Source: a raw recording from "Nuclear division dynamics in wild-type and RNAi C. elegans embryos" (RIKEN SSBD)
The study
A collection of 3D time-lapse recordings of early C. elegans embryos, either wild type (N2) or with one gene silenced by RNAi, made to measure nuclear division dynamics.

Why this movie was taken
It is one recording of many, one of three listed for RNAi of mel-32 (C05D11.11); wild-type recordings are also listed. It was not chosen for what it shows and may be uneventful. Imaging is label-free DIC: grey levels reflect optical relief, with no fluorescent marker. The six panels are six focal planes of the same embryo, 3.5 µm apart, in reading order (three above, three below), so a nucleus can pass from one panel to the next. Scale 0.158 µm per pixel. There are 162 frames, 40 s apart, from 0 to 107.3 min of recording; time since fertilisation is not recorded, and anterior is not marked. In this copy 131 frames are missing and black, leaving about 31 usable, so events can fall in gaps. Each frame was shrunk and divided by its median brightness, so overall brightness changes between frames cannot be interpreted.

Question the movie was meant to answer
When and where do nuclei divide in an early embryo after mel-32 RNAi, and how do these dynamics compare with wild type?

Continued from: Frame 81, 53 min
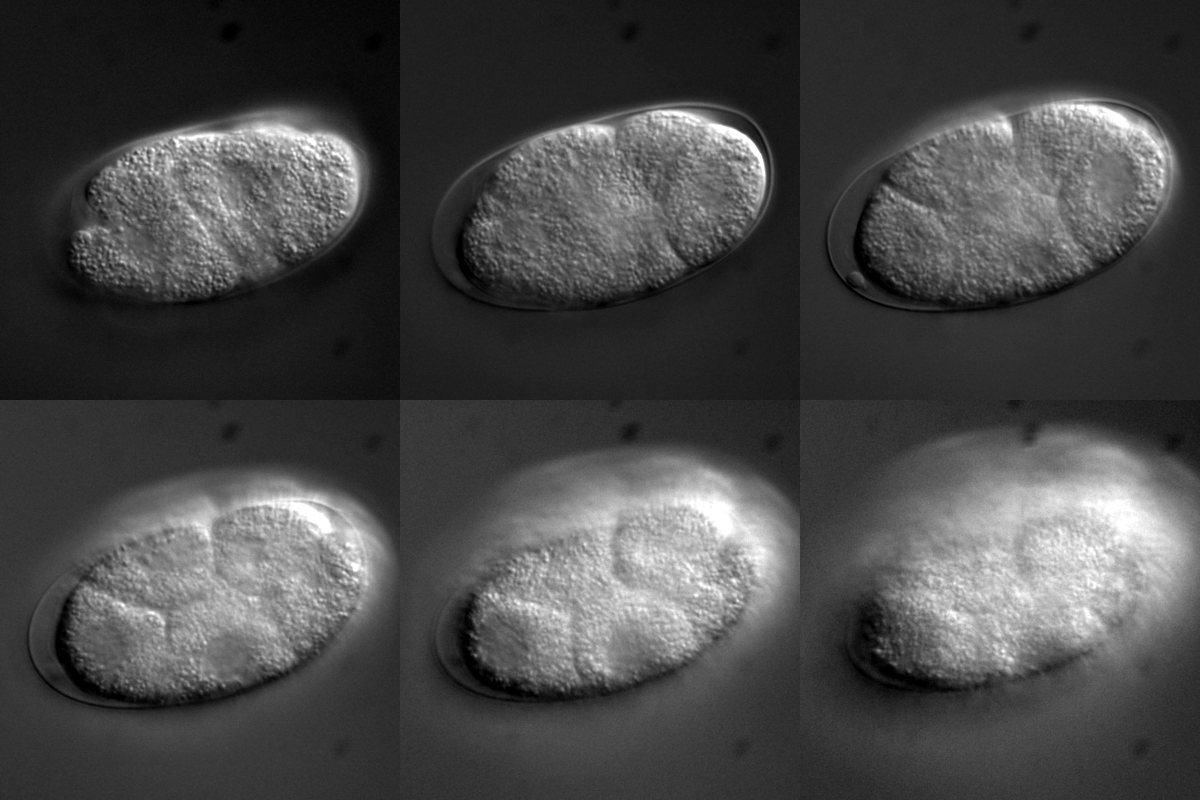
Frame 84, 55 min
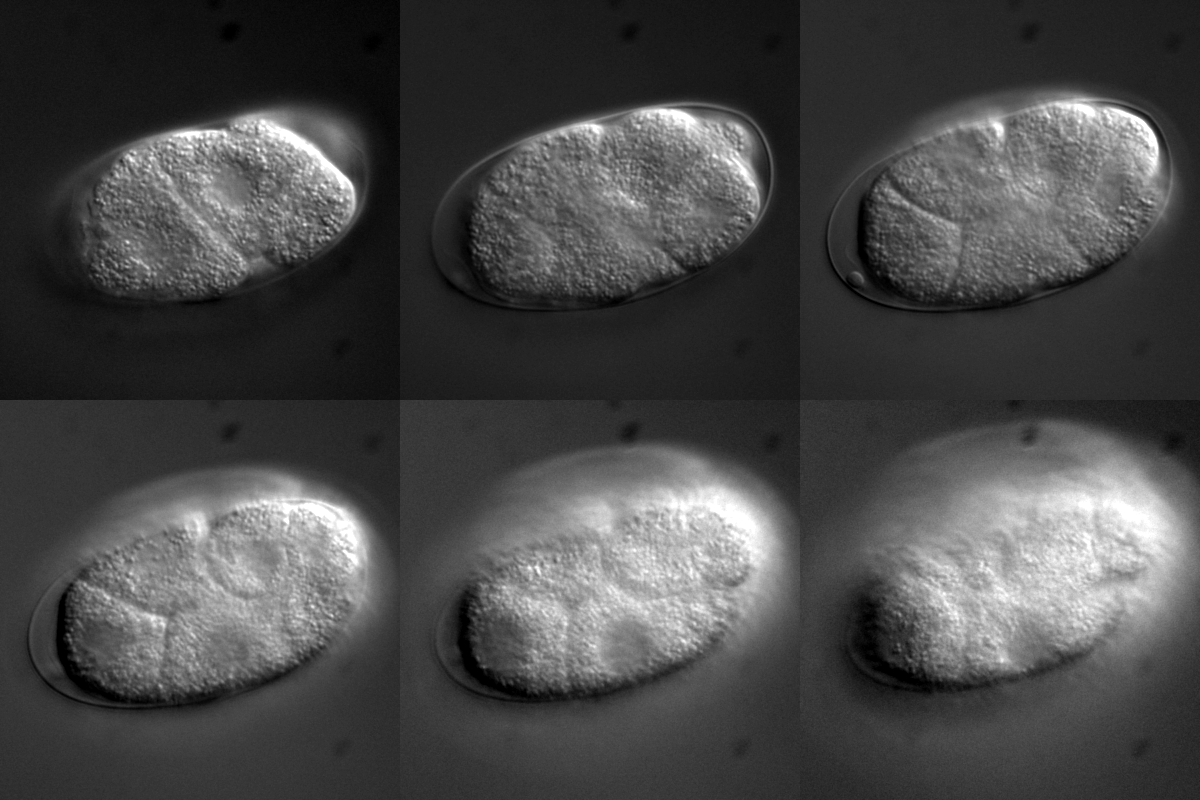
P2 has probably begun mitosis while EMS's daughters return to interphase. P2's broad yolk-free zone, still visible at 54 min in the second and third planes, no longer forms a distinct nuclear disc at 55 min. Only a diffuse smooth patch remains, consistent with envelope breakdown, though a depth shift is possible. No furrow is visible, so the embryo is still at about seven cells. P2 trails EMS by roughly five minutes, which fits wild-type order and shows no obvious mel-32 delay.

E now has a sharply bounded, round nucleus in the fourth plane, where its outline was indistinct at 53 min, so its envelope has re-formed and the nucleus is swelling. MS's nucleus is less clear.

The posterior cells have drawn away from the shell, and a notch has opened there in the upper planes, mostly after 54 min. Mitotic rounding of P2 and E's settling probably cause this. The ABa and ABp daughters keep intact nuclei and meet along sharper, straighter borders, probably as adhesion matures between divisions.

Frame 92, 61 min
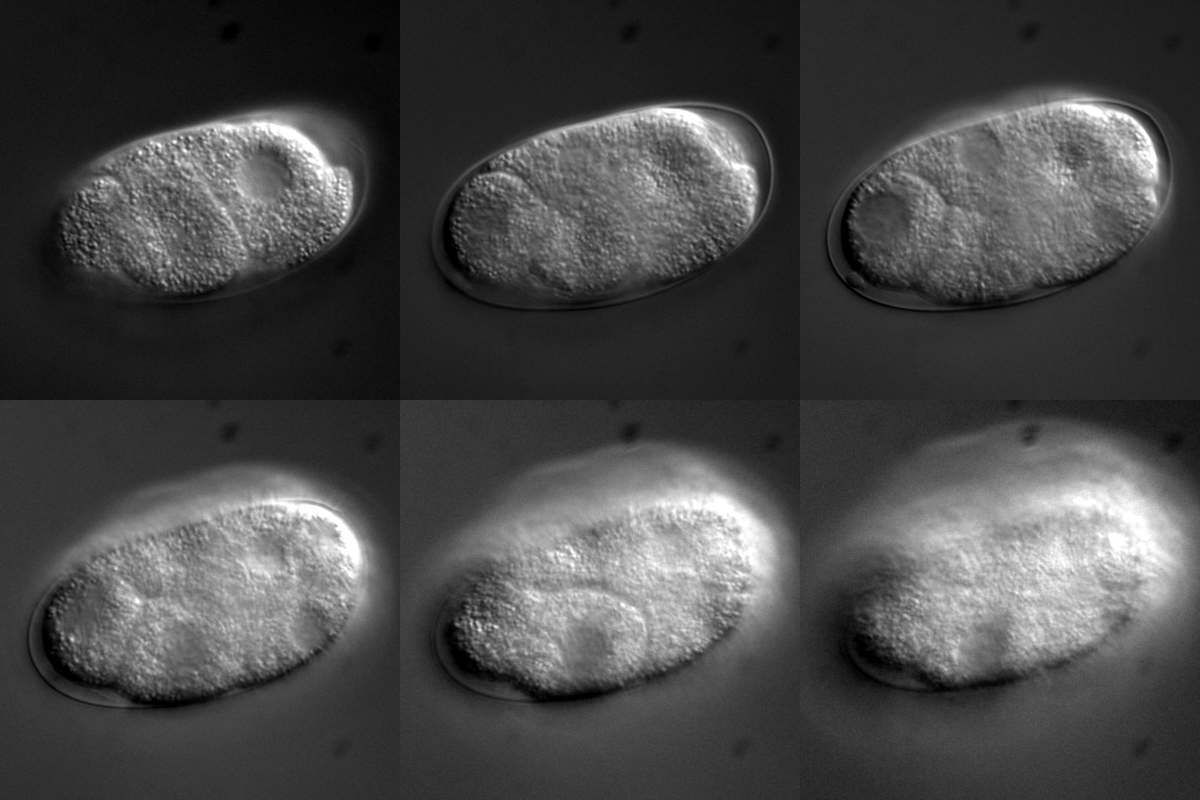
The AB daughters are rearranging between left and right while they approach their next mitosis. The clearest skew is in the ABp pair: the deep daughter's nucleus moves about 6 µm anteriorly, while the shallow one moves about 4 µm posteriorly. In the ABa pair, the shallow daughter shifts posteriorly. The deep one rises by about a plane and moves about 4 µm ventrally, but only about 1 µm anteriorly, as its cell fills the anterior gap. In normal embryos, chiral actomyosin flow during the ABa and ABp divisions skews their spindles and starts left–right asymmetry (PMC7394549). This later shift may continue that rearrangement, but its force is not visible here. Left AB cells normally lie ahead of right ones, so the deep pair is probably ABal and ABpl. With ventral toward EMS, this fits normal handedness, if the images are not mirrored.

Three of these cells are rounder around large, intact nuclei, suggesting late interphase or prophase. ABar's nucleus is indistinct: it may have entered mitosis or left focus.

P2 has probably divided during the unseen interval: an indentation and faint boundary now split the posterior end, with a nucleus-like smooth patch deeper down. That would make eight cells, C and P3 included. There is still no obvious mel-32 delay.

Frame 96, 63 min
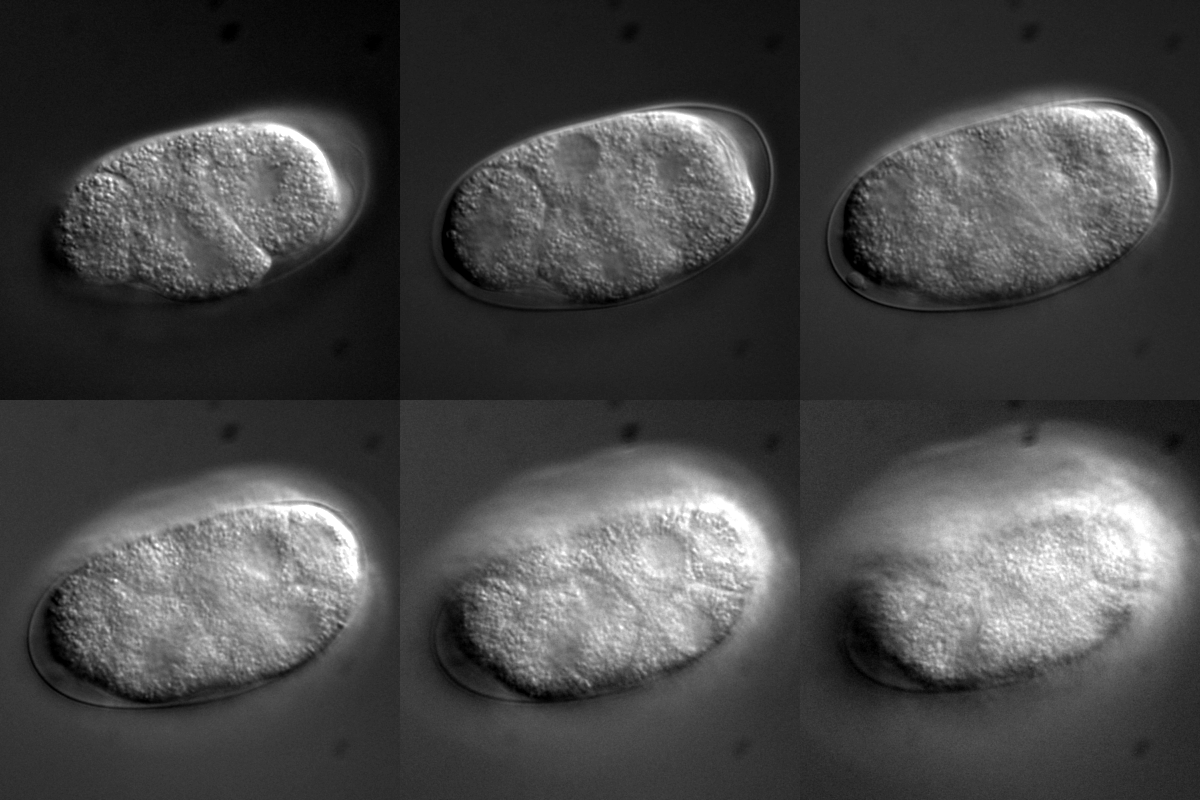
The four AB granddaughters are entering mitosis nearly together, while MS and E remain in interphase. ABal and ABpl have lost the large round nuclei they carried at 61 min, and the shallow posterior AB cell, probably ABpr, keeps only a diffuse patch. ABar contains a stretched, yolk-poor zone in the first plane that is probably its spindle. Loss of several nuclear discs within about two minutes fits envelope breakdown better than a shared focus shift, because a nucleus at MS's position stays sharp in the second plane. I cannot confirm that any AB furrow has formed.

This round comes about 15 minutes after the last AB divisions, so the AB cells remain roughly synchronous and ahead of the EMS lineage, as in wild type.

Deep in the posterior, boundaries now separate a cell with a round nucleus, probably E, from two cells at the pole. This strengthens the case that P2 has divided into C and P3. I still see no obvious mel-32 delay.

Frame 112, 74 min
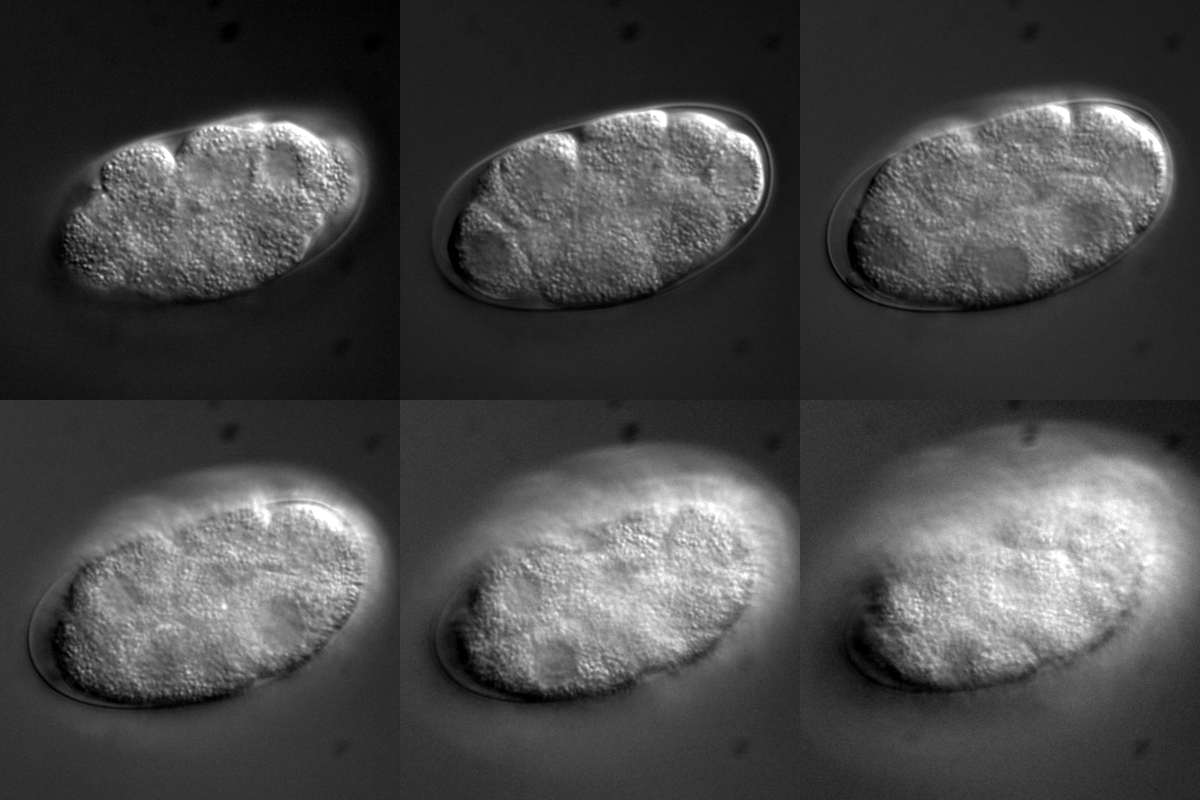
The AB lineage has very probably finished its third round of division and is back between mitoses, taking the embryo to at least about 12 cells. Where four large AB cells had been losing their nuclei, smaller cells now carry round, sharply bounded nuclei. One lies at the anterior tip in the second plane, with others dorsally in the third and fifth. Furrows and anaphase fell in the 11-minute gap, so I cannot assess synchrony. The large nuclei suggest well-advanced interphase or prophase.

MS has probably just divided. Its sharp nuclear disc is gone, and two domed ventral cells now flank a deep cleft at the place it occupied. Each holds only a soft, yolk-poor patch, as expected of cells still rounded after cytokinesis with nuclei not yet rebuilt. The alternative is that the front cell is a neighbouring AB descendant and MS is still in mitosis behind it. A second cleft sets off a posterior ventral cell. Several posterior nuclei are visible, but I cannot tell whether E has divided.

In normal embryos, MS signals through Notch to neighbouring AB descendants at about this stage. Continued AB division still argues against a cell-cycle block after mel-32 RNAi, though a modest delay is not excluded.

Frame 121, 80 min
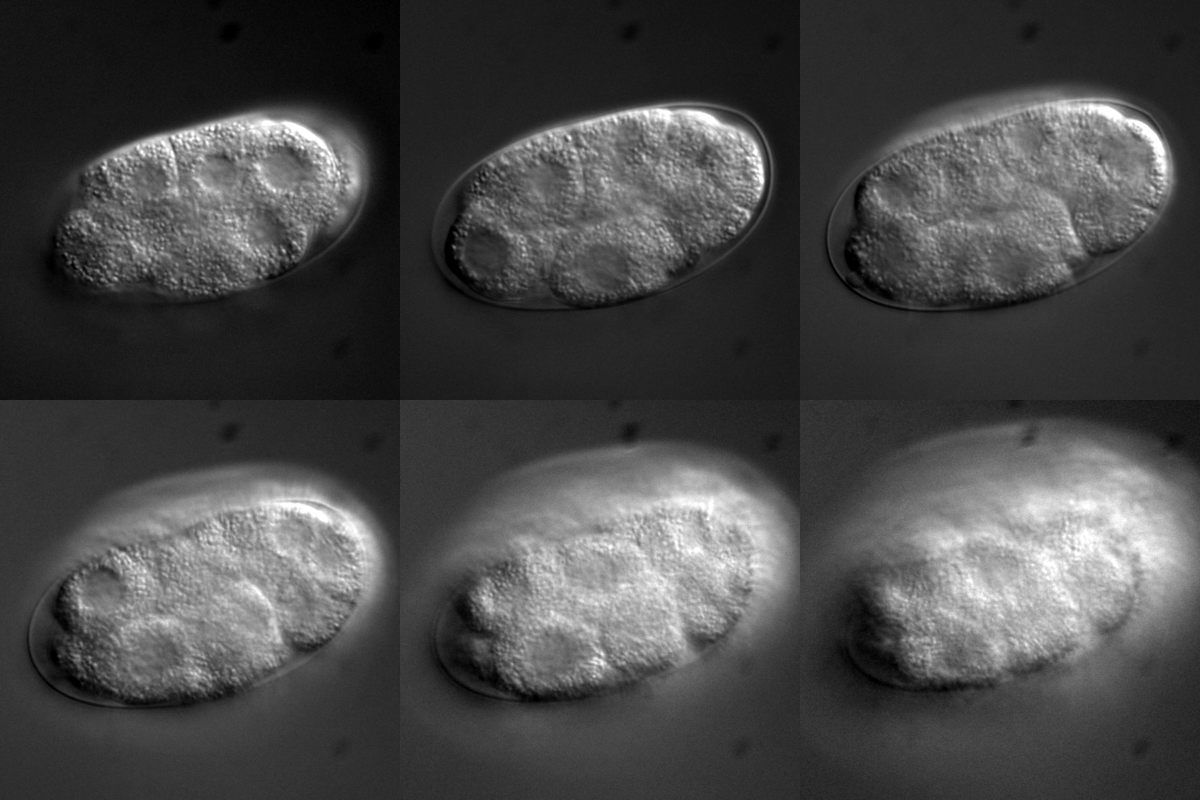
The AB descendants are still between mitoses and the posterior lineages are probably just finishing a round, so the embryo has perhaps 14–15 cells. Where two ventral cells held only soft patches at 74 min, each now has a round, sharp nucleus about 5.5 µm across, on either side of the boundary between them in the first plane. These are probably the two MS daughters with rebuilt nuclei. A smaller ventral nucleus, about 4 µm across and 6 µm below the surface, lies two planes deeper. It may be a newly formed E daughter, but I cannot pair it.

The ventral clefts have closed, leaving a thin, straight boundary between the two probable MS daughters, as expected when cells rounded for division relax and adhere again.

The AB nucleus at the anterior tip is larger and sharper, and dorsal and posterior-ventral cells have similarly large ones, so the next AB round is probably near. Dorsally, a domed border and a notch now separate AB cells from posterior cells. The large posterior-dorsal nucleus seen in the third plane is no longer clear there, so C may have divided or moved.

EMS-lineage division before the next AB round matches wild-type order, with no obvious mel-32 arrest.

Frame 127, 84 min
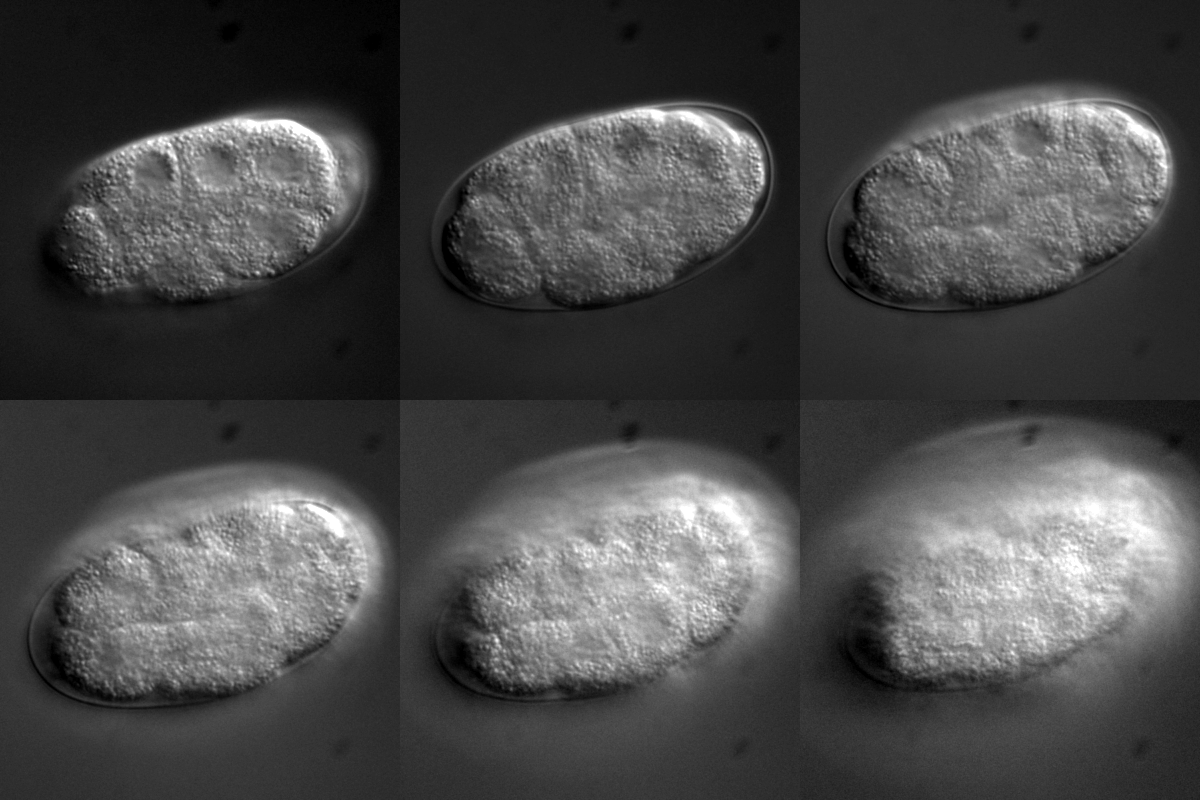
The eight AB descendants are entering their next mitosis nearly together, while several ventral EMS-lineage cells stay in interphase. The nucleus at the anterior tip and the large dorsal ones remain distinct at 81 min, blur or vanish by 83 min, and by 84 min leave only diffuse, yolk-poor patches through most planes. Nuclear envelope breakdown explains this better than a focus shift, because two ventral nuclei on either side of the same boundary, probably the MS daughters, stay sharp in the first plane. The third ventral nucleus, about 6 µm deep and probably in an E daughter, also stays sharp in the third plane throughout.

The dorsal domed border flattens and its notch shallows by 84 min, so the cells are also reshaping, but I see no definite AB furrow and count no new cells yet.

AB cells entered their previous mitosis at 61–63 min, making this cycle about 20 minutes (18–23). In three wild-type recordings of the same collection the matching interval is about 16–17.5 minutes, so this AB cycle is slower. The preceding AB cycle was also slightly long, about 17 against 14–16 minutes. Mild mel-32 slowing would fit, but so would a cooler recording, since temperature is not given.

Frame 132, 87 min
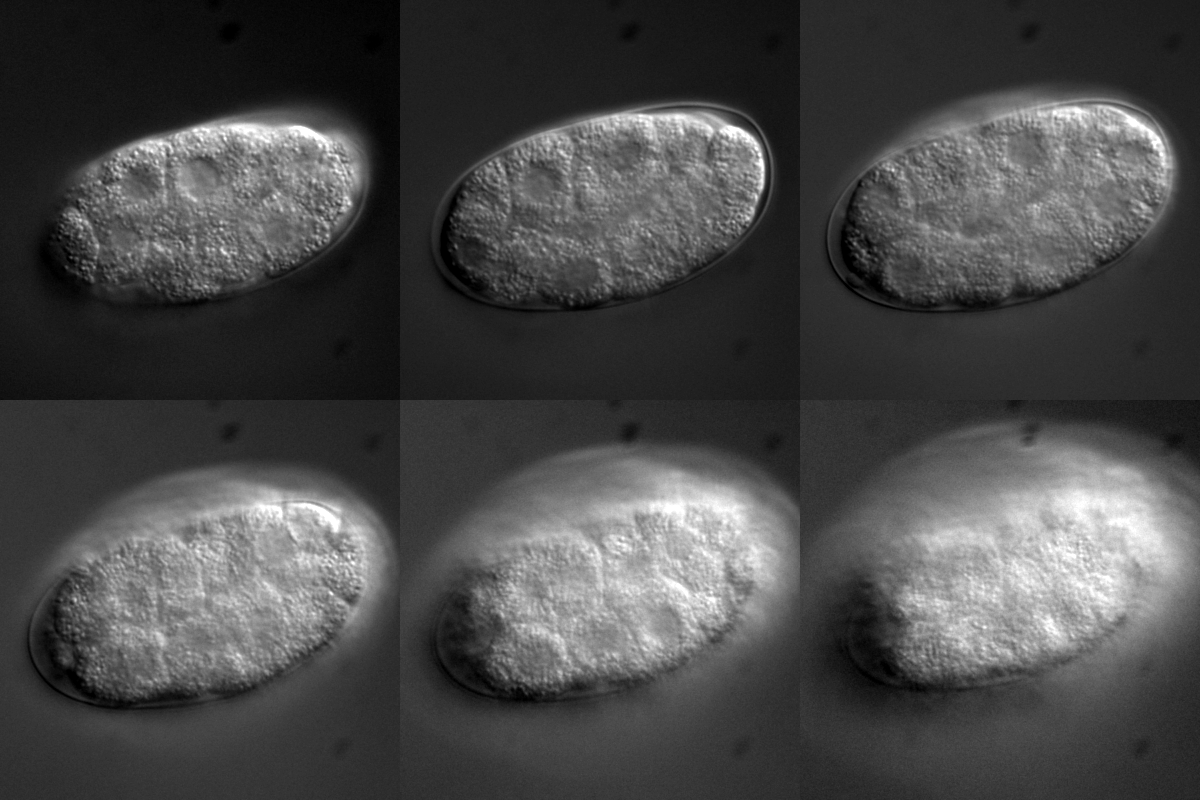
The AB lineage is leaving mitosis, and its daughters are rebuilding nuclei. Where diffuse, yolk-poor patches lay at 84 min, round nuclei have returned in several places: one near the dorsal surface in the second plane, others near the poles in the third, and at least two in the fifth with sharp new cell boundaries around them. New boundaries, plus partial filling of the gap at one pole in the first plane, indicate that cytokinesis accompanied nuclear reassembly. If all eight AB cells divided, the embryo has roughly 22–24 cells, but I cannot pair every daughter. The dorsal cleft has shallowed further, as expected when rounded cells divide and re-adhere.

The three ventral nuclei, probably two MS daughters and one E daughter, stay intact. The two probable MS nuclei shift about 3–5 µm anteriorly, and the front one also sinks and now appears clearly in the second plane. The deeper E-like nucleus hardly moves relative to the ventral surface. Neighbouring divisions could push these cells, so I would not call this gastrulation.

Passing from envelope breakdown to new nuclei in three to six minutes shows no mitotic delay after mel-32 RNAi, so any slowing of the AB cycle lies in interphase.

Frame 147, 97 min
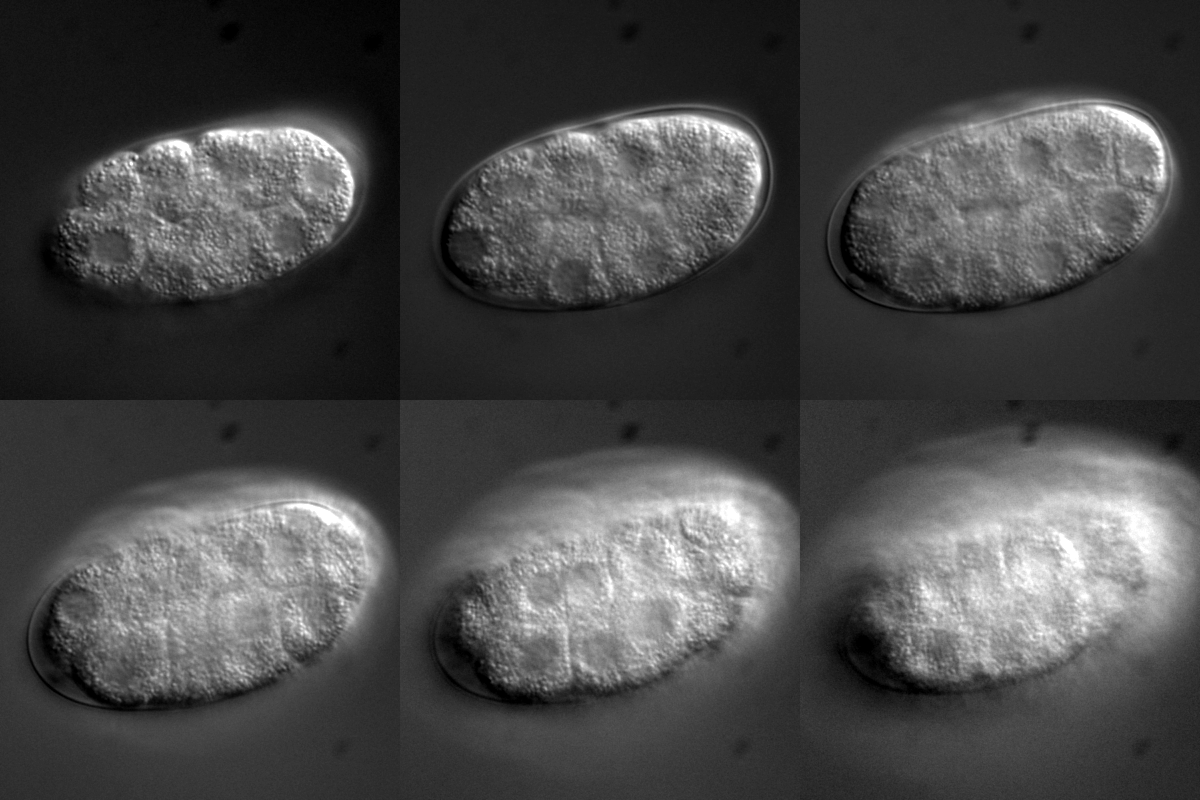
The AB descendants are now in interphase, while the probable MS daughters have very likely gone through mitosis. Many round, well-bounded nuclei now stand out in every plane but the deepest. They include a close pair in the fifth plane, separated by new, straight boundaries from other nucleated cells. Neighbouring cells have adhered along flat borders after the AB round.

The two sharp ventral nuclei on either side of the anterior ventral boundary are still intact at 91 min and gone by 97 min. Smaller, domed cells separated by clefts occupy that surface instead, which suggests recent division with cortical rounding. That places their mitosis between 91 and 97 min, unseen.

The deeper ventral nucleus, probably that of an E daughter, does not divide with them. A nucleus at its site remains round and lies about 9 µm below the ventral surface, against about 7 µm at 87–91 min. Dividing later than MS descendants fits the E lineage, and the inward shift may be the start of ingression. In normal embryos the two E daughters begin to internalise at the 26-cell stage (PMC3583717). Displacement by rounding neighbours is the alternative.

The embryo probably has about 24–28 cells, though I cannot count them exactly. Nothing indicates arrest after mel-32 RNAi.

